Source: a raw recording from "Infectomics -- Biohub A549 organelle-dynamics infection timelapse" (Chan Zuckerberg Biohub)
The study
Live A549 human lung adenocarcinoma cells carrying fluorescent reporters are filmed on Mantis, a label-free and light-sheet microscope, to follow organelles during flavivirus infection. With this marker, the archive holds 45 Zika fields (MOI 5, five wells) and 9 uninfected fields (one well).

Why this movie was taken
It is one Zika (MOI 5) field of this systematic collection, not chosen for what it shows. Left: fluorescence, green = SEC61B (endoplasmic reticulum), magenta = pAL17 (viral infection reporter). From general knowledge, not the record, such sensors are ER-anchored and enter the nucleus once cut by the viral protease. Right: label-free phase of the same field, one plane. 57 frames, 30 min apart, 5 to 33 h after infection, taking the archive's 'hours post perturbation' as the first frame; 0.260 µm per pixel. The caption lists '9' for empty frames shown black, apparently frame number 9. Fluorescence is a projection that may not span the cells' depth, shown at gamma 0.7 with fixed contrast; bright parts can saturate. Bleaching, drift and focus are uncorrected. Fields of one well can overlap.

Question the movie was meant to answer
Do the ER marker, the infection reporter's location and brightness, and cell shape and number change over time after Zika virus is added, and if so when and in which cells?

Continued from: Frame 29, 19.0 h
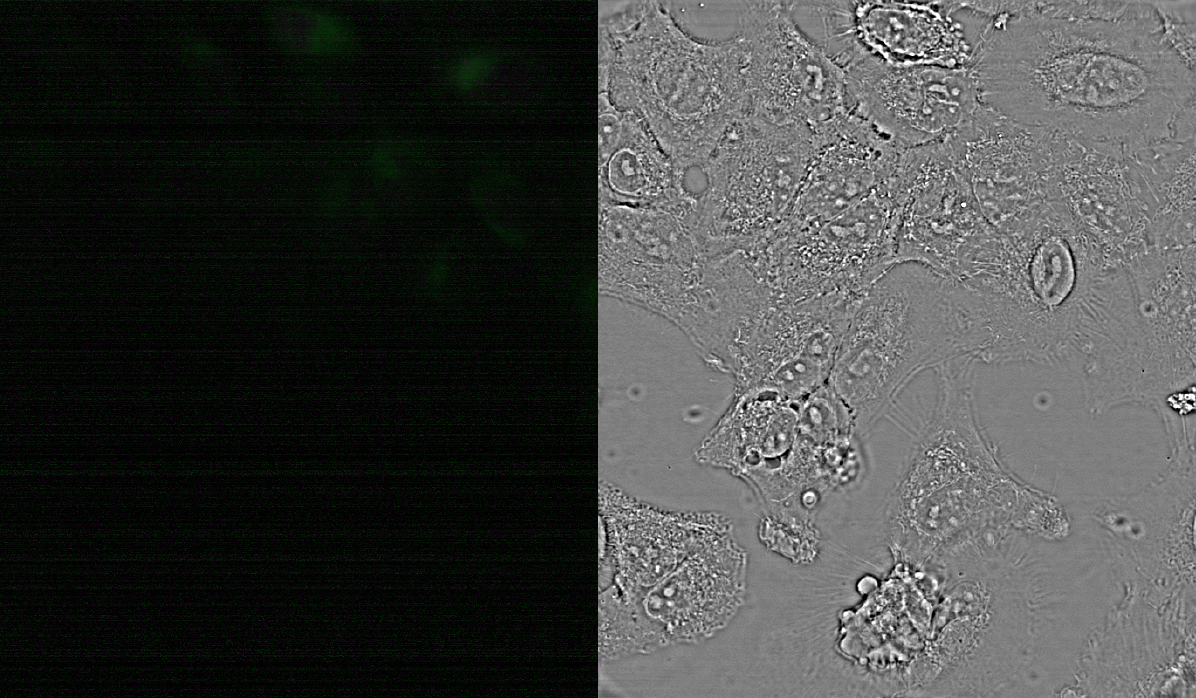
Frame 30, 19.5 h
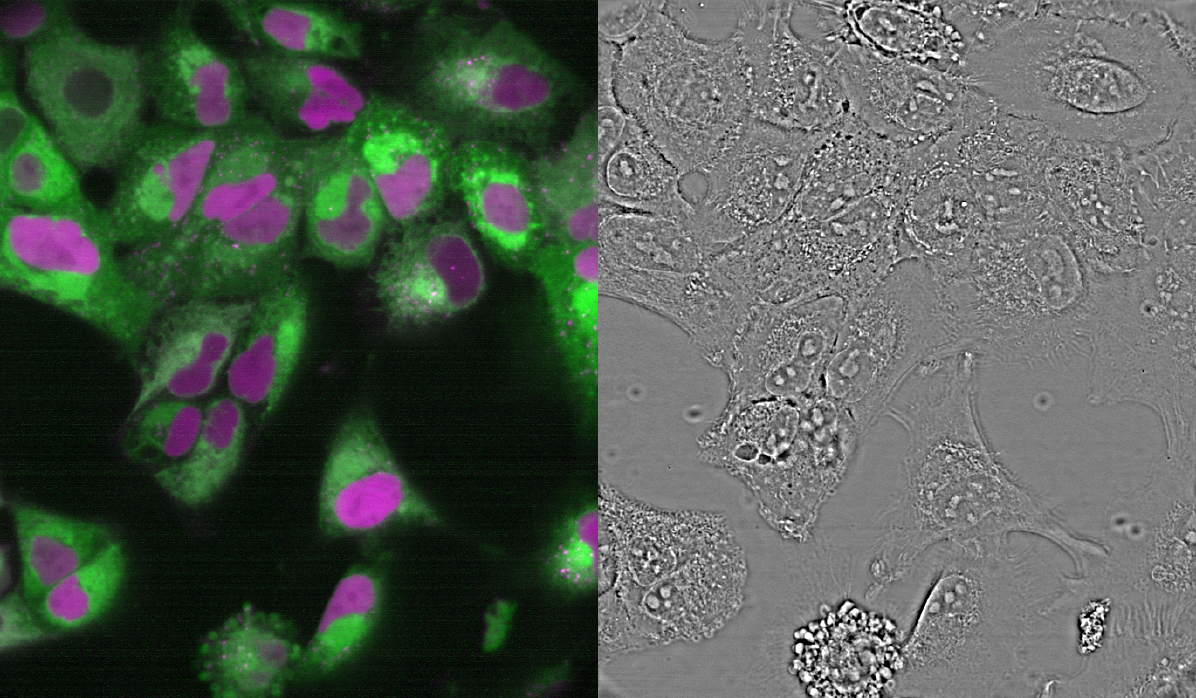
The second death now looks clearly apoptotic. The cell that collapsed at 19.0 h has rounded into a ball of blebs, with SEC61B in many of the protrusions and only a small reporter-containing remnant inside. Apoptotic actomyosin contraction would pinch ER-filled cytoplasm outward this way. Its neighbour keeps a reporter-rich nucleus beside a dense ER cap, so strong nuclear reporter does not by itself mean imminent death.

Fluorescence returns, confirming that the dark frame was an imaging failure. The ER-bright cluster cell, whose nucleus curves deeply around dense ER, has lost about a third of its nuclear reporter since 18.5 h while its cytoplasm has brightened, so soluble reporter is leaking out or no longer being held in. The SEC61B rim and nucleoli persist, so this is not mitosis. A local envelope rupture under strain is possible, as is pore damage; NS3 cuts nucleoporins in other work (PMC7354628).

In the candidate beside the gap, the nucleus is broad and only modestly concave against its ER patch as the cell spreads again, so the dent is not fixed. Its nuclear reporter rises for the first time, by more than half, and the dark-nucleus daughters gain too, all consistent with protease reaching late starters.

The retracted upper-edge cell still holds nuclear reporter. The pale upper-left nucleus still holds no more reporter than its cytoplasm.

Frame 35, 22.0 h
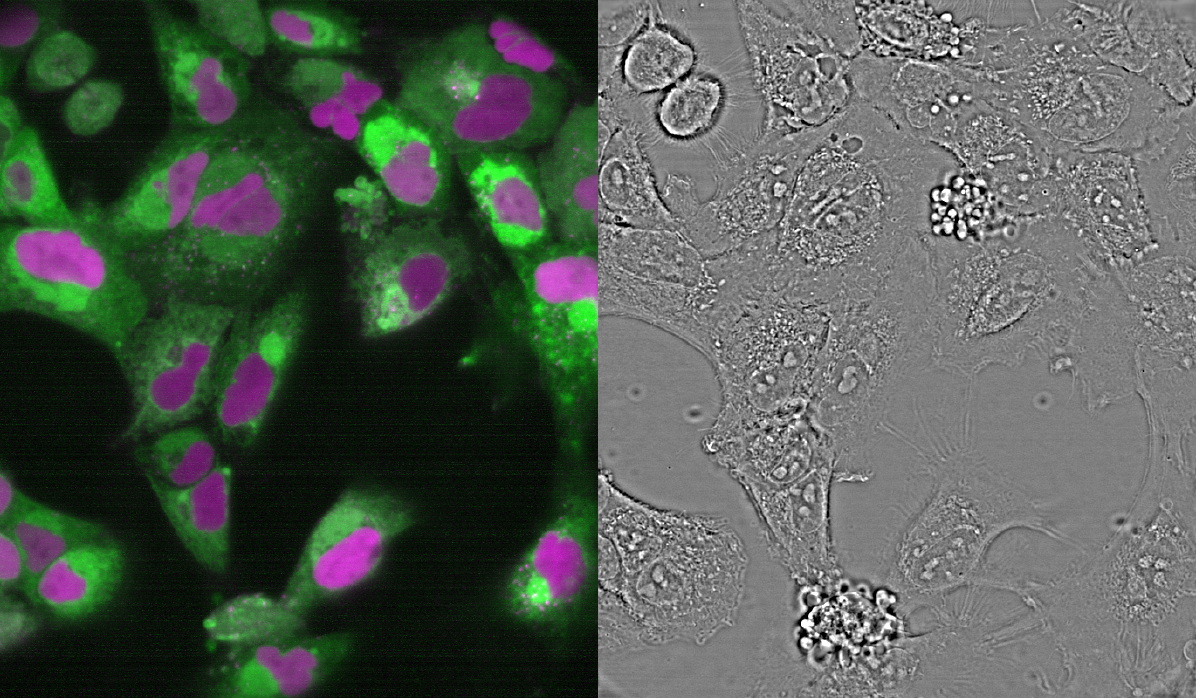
The sheet now shows death and division side by side. The ER-bright cluster cell keeps its deeply ER-indented nucleus through 21.5 h, then by 22.0 h collapses into a tight cluster of blebs, the third apoptosis-like death. Before dying it had filled its nucleus with reporter, compacted its ER against that nucleus and then let the reporter drain into the cytoplasm, leaving about a quarter of the peak by 21 h. Loss of the nuclear barrier thus came hours before collapse, and virus-induced stress is a plausible cause.

The pale upper-left cell loses its clear nuclear outline by 21.5 h and becomes two rounded daughters at 22.0 h, still without visible nuclear reporter. It probably expresses little sensor, so its darkness cannot be read as freedom from virus.

ER also compacts from a diffuse patch into a sharp ball beside the nucleus next to the dark-nucleus daughters, about 40 square micrometres, and persists from 20.5 h. The gap-side cell notches its nucleus, contracts and respreads with an oval one, but its nuclear reporter keeps rising, so it too now shows the reporter sign. The upper-middle reporter-bright nucleus becomes deeply multilobed, cause unclear. The brightest-nucleus cell migrates toward the second corpse.

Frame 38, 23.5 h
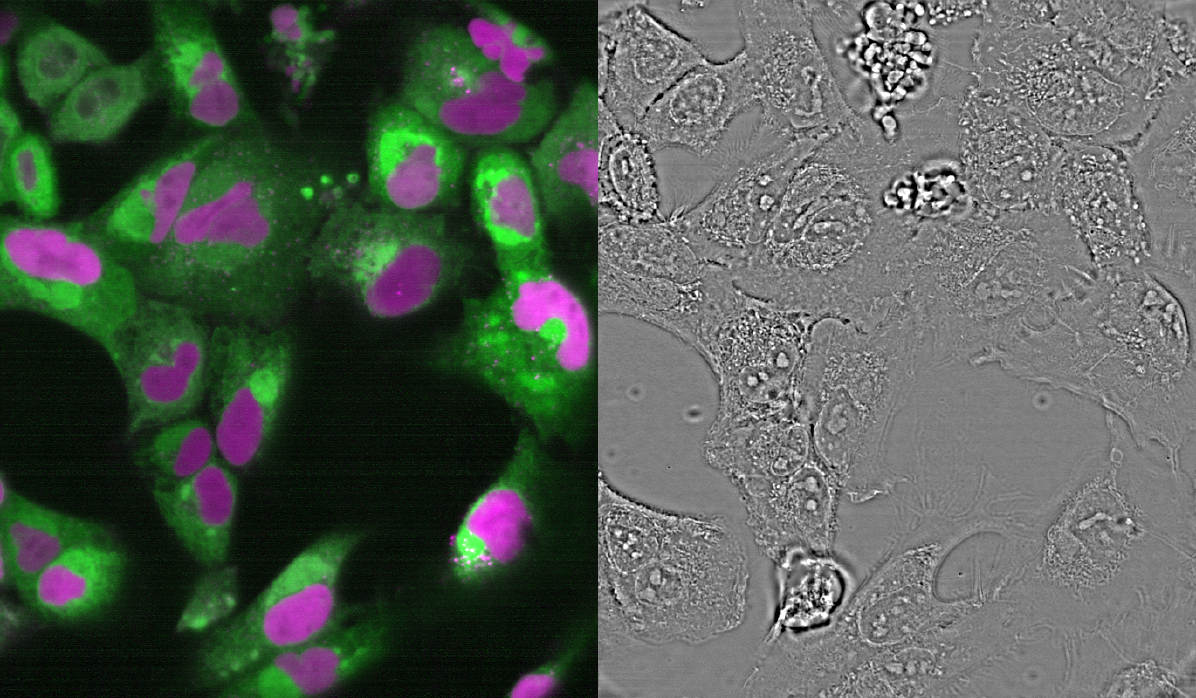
Apoptosis-like death takes another cell with strong nuclear reporter. The multilobed-nucleus cell stays intact through 22.5 h, then by 23.0 h breaks into blebs with separate reporter fragments, suggesting its nucleus has fragmented. By 23.5 h blebbing debris replaces the retracted upper-edge cell, probably a fifth death, although the neighbouring corpse may have drifted into it. Most of the dead had held reporter in their nuclei at some stage, but so do many survivors, so release is not a reliable predictor.

The right-edge cell is now the strongest infection candidate: its nucleus, about half again as bright with reporter as at 21 h, wraps like a horseshoe around a compact ER ball, while denser ER patches dot its cytoplasm. Such scattered ER clusters move toward the nucleus and merge in other Zika-infected cells (PMC10754076). Two overlapping nuclei remain possible. Its lower neighbour draws in around a dense ER cap ringed by reporter puncta as its own nuclear signal climbs. The gap-side nucleus bends and relaxes again and now holds nearly three times its 18.5 h reporter, whereas the ER ball beside the dark-nucleus daughters persists.

The pale daughters flatten and rebuild nuclei that hold little more reporter than their cytoplasm.

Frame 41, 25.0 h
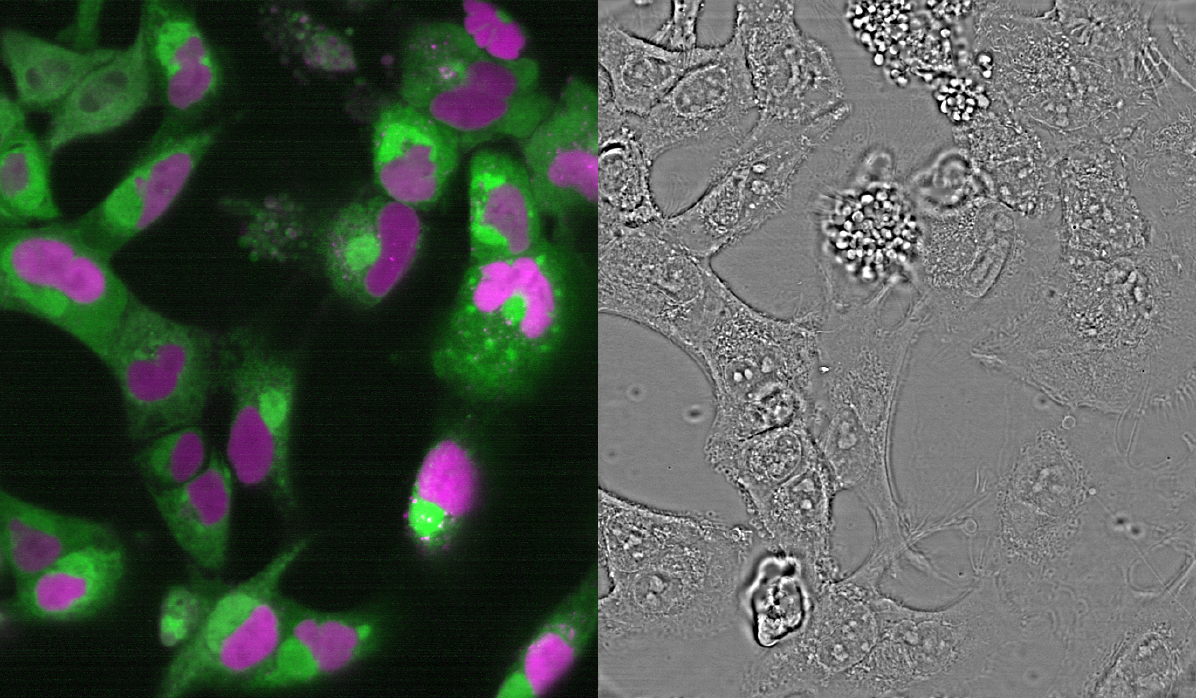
A sixth cell dies abruptly, while surviving cells pack their ER into denser bodies. The large flat cell in the sheet, with the broad, ragged nucleus, still looks spread at 24.0 h. By 24.5 h it has collapsed onto retraction fibres as a mass of SEC61B-filled blebs around reporter fragments, as in apoptosis with nuclear breakup. By 25.0 h most of its fluorescence is gone, probably because its membrane fails and soluble reporter leaks out. Its nuclear reporter was only moderate, so brightness again did not forecast death.

The lower right cell now rivals the horseshoe cell as an infection candidate: its loose ER cap condenses into a compact ball ringed by reporter puncta beside a reporter-filled nucleus. Phase shows the cell still spread while SEC61B fades from its outskirts, so ER is probably withdrawing inward, as reported for Zika (PMC10754076), rather than the cell simply shrinking.

The horseshoe persists and gains lobes, making a transient dent unlikely. The gap-side cell contracts again, its nucleus curving around a newly compact ER patch. With its nuclear reporter now nearly three times the 18.5 h level, it joins the candidates, its first denting having come before its reporter gain.

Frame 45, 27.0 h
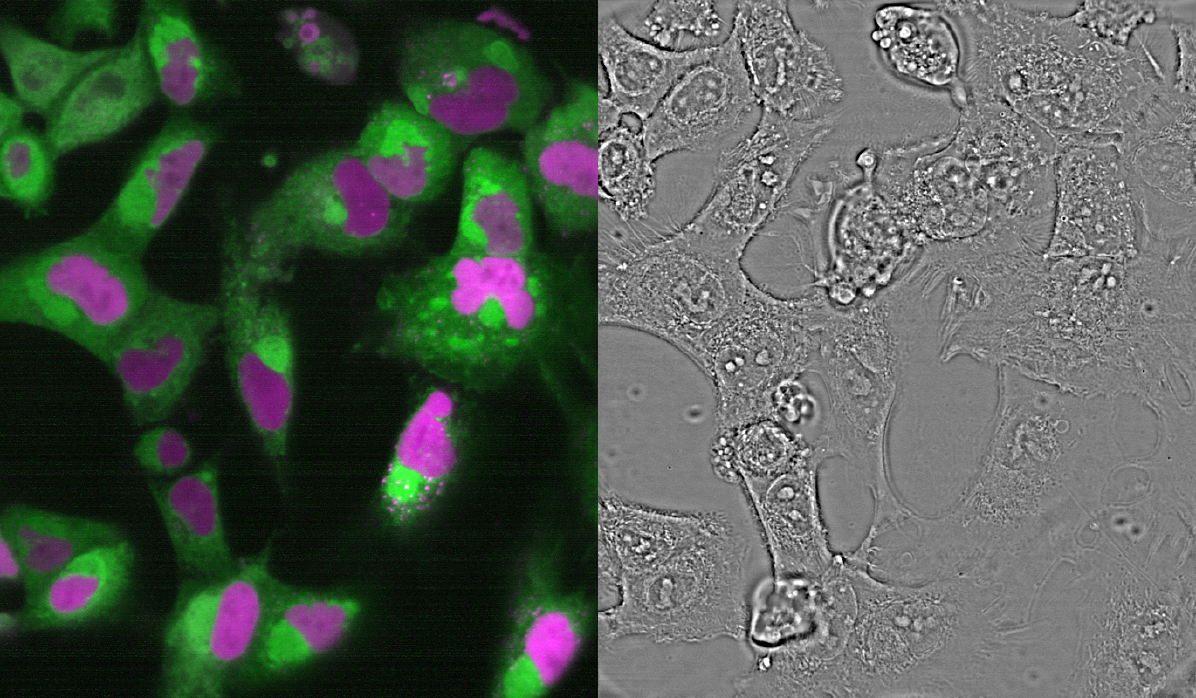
The strongest infection candidates are now losing normal nuclear shape while staying alive. In the lower right cell, the nucleus is a smooth oval through 26.0 h, pushes out a small nub at 26.5 h and carries a round, reporter-filled bulge by 27.0 h, at the pole away from the ER ball. Probably nucleoplasm is herniating where the lamina is weak; reporter stays confined, so gross envelope rupture is unlikely. Reporter puncta scatter from the ER ball into a halo. Phase shows the cell still spread, against apoptotic collapse, although this could precede death.

The horseshoe nucleus grows more lobed around its persistent ER ball. In the gap-side cell, which has moved up beside the sixth corpse with a kidney-shaped nucleus, the ER ball instead shrinks as its cytoplasm extends into the space the debris occupied, so such balls can loosen when cells respread. Its nucleus keeps most of its reporter, so the two signs can part.

That corpse's blebs scatter, then coalesce into a swollen mass without reporter, consistent with secondary necrosis. I see no clear new death or division.

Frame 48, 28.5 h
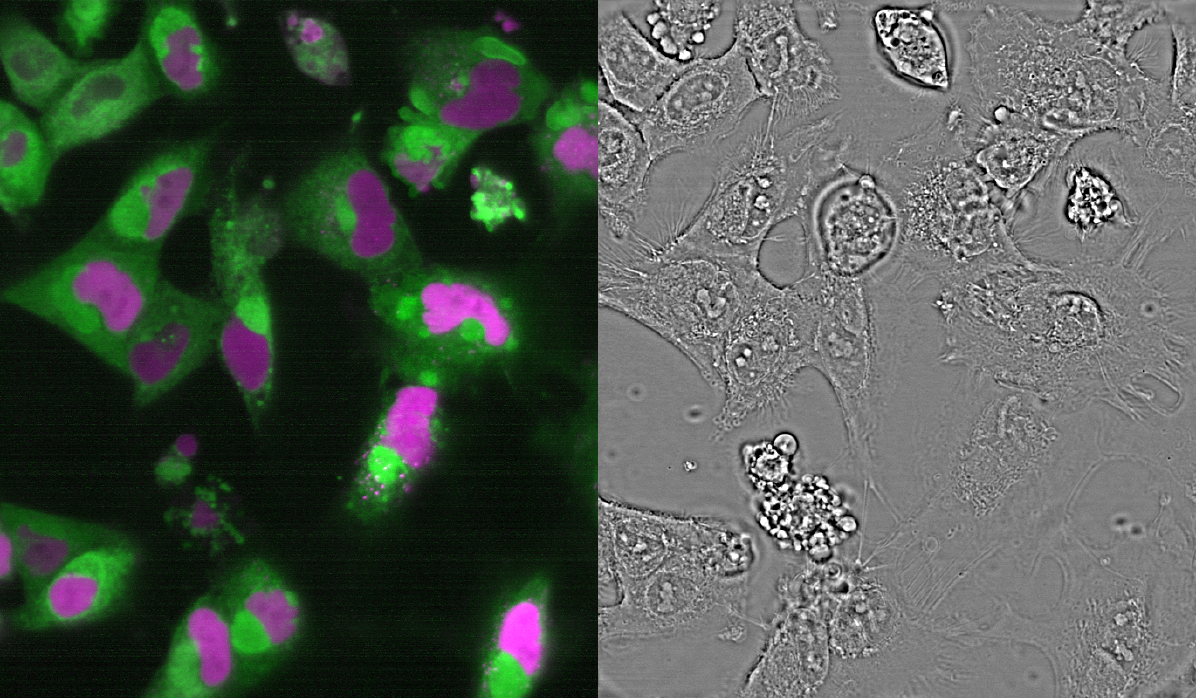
Death now comes in a burst, while the strongest infection candidates survive. The moderately reporter-filled cell directly above the horseshoe cell is spread at 27.0 h, blebs by 27.5 h and is a detached ball of SEC61B-filled blebs by 28.0 h, as in apoptosis. Two small-bodied cells below the sheet follow: the upper is already rounded at 27.0 h, and both have broken into vesicles with separate reporter remnants by 28.0 h. The upper is the surviving sister from the 8.5 h division, which outlived its twin by 13 h, and the lower is one of the once-dark daughters, whose nucleus had since gained reporter. By 28.5 h the ER-bright cell in the upper right cluster contracts with ER-filled blebs around its nucleus, probably starting the same course. Such clustering in time fits late viral cytotoxicity, but local crowding or stress could contribute.

The horseshoe nucleus stretches and turns as one body around its ER ball, making two overlapping nuclei less likely. In the cell below, the nuclear bulge widens and broadly rejoins the nucleus without losing reporter, so large-scale shape change now fits better than a narrow herniation. The pale, reporter-poor cells stay intact.

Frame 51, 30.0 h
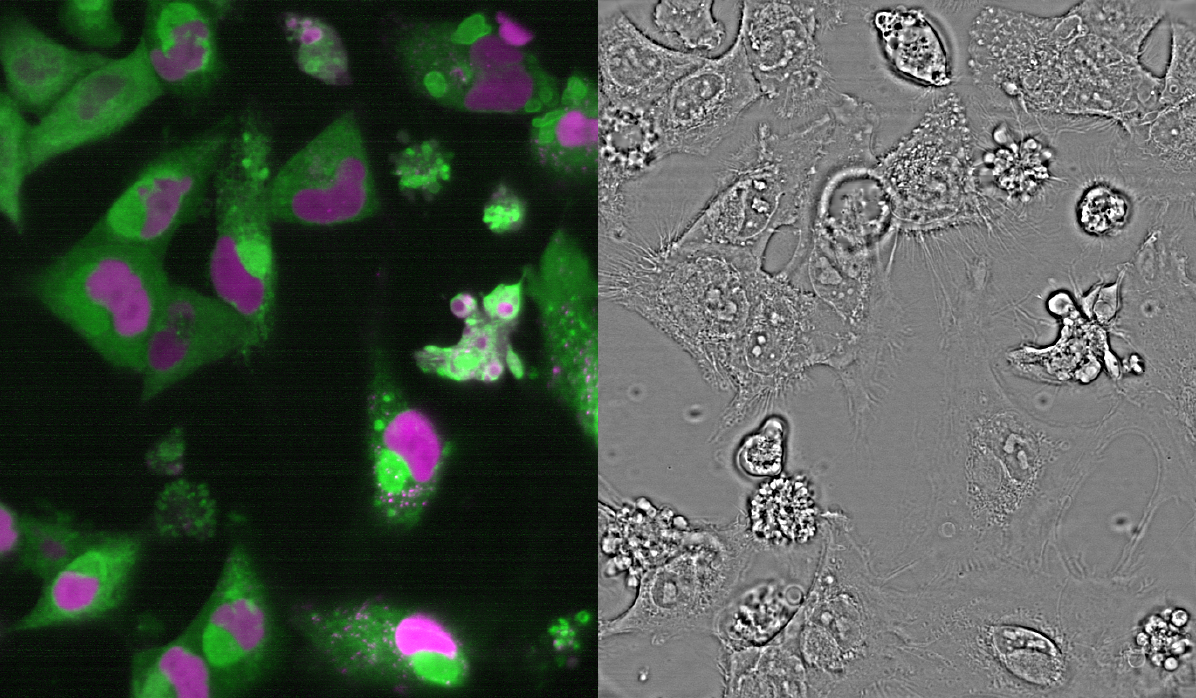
The horseshoe cell, one of the two strongest infection candidates, now dies, giving a second cell after the ER-bright cluster cell in which a reporter-filled nucleus, compacted ER and death follow one another. It is spread at 28.5 h, but by 29.0 h has contracted into large SEC61B-filled blebs around a reporter-rich core. By 29.5 h the reporter lies in separate round bodies, probably nuclear fragments, and by 30.0 h the remnant is shrunken and angular. Late viral cytotoxicity is plausible. The ER-bright upper-right cell also completes its apoptosis-like collapse by 29.0 h. Two reporter-dim cells at the left edge follow, one beside the pale group blebbing by 29.5 h and one in the lower cluster by 30.0 h, so the burst spreads well beyond the bright candidates.

The lower candidate survives: its nucleus folds at 29.0 h, then smooths into a bean around the persistent ER ball, making the earlier bulge a reversible deformation. Reporter puncta collect beside that ball. The bottom-right cell shows the same pairing of dense ER and bright nucleus, yet extends cytoplasm, so the pattern does not mean immediate death.

Reporter fades from the two corpses below the sheet, consistent with leakage. The pale daughters stay spread.

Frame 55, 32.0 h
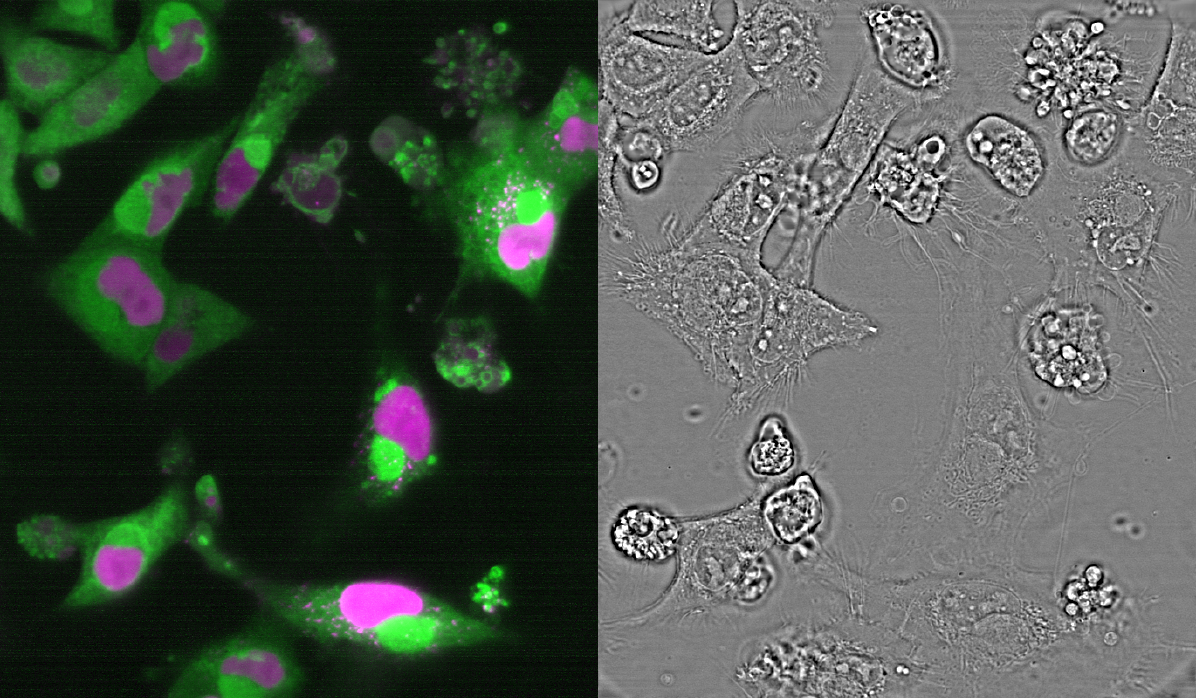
Deaths continue, but the brightest infection candidates are not the ones dying. The triangular cell is the gap-side candidate, which dented its nucleus from 17.5 h, gained nuclear reporter from 19.5 h and formed an ER ball by 25 h that had since loosened. It is spread at 30.5 h, with a bent nucleus, and by 31.0 h is a blebbing body on retraction fibres. Its reporter initially stays in one curved nuclear remnant, then fades by 32.0 h. The broad-nucleus cell near the upper right collapses in the same half hour and sheds SEC61B-rimmed blebs. Both had moderate reporter, so death needs neither the strongest reporter release nor an ER ball that persists. Late viral damage remains plausible, with different cells reaching it by different routes.

A cell migrating in from the right shows the fullest candidate pattern: an intensely reporter-filled, indented nucleus against a dense ER ball, with reporter puncta nearby, probably endolysosomes or sensor aggregates. It, the lower candidate and the spreading bottom-right cell all survive.

The horseshoe cell's corpse swells by 31.5 h, then loses its diffuse fluorescence while ER vesicles remain, consistent with secondary necrosis releasing soluble contents. The pale cells stay spread.

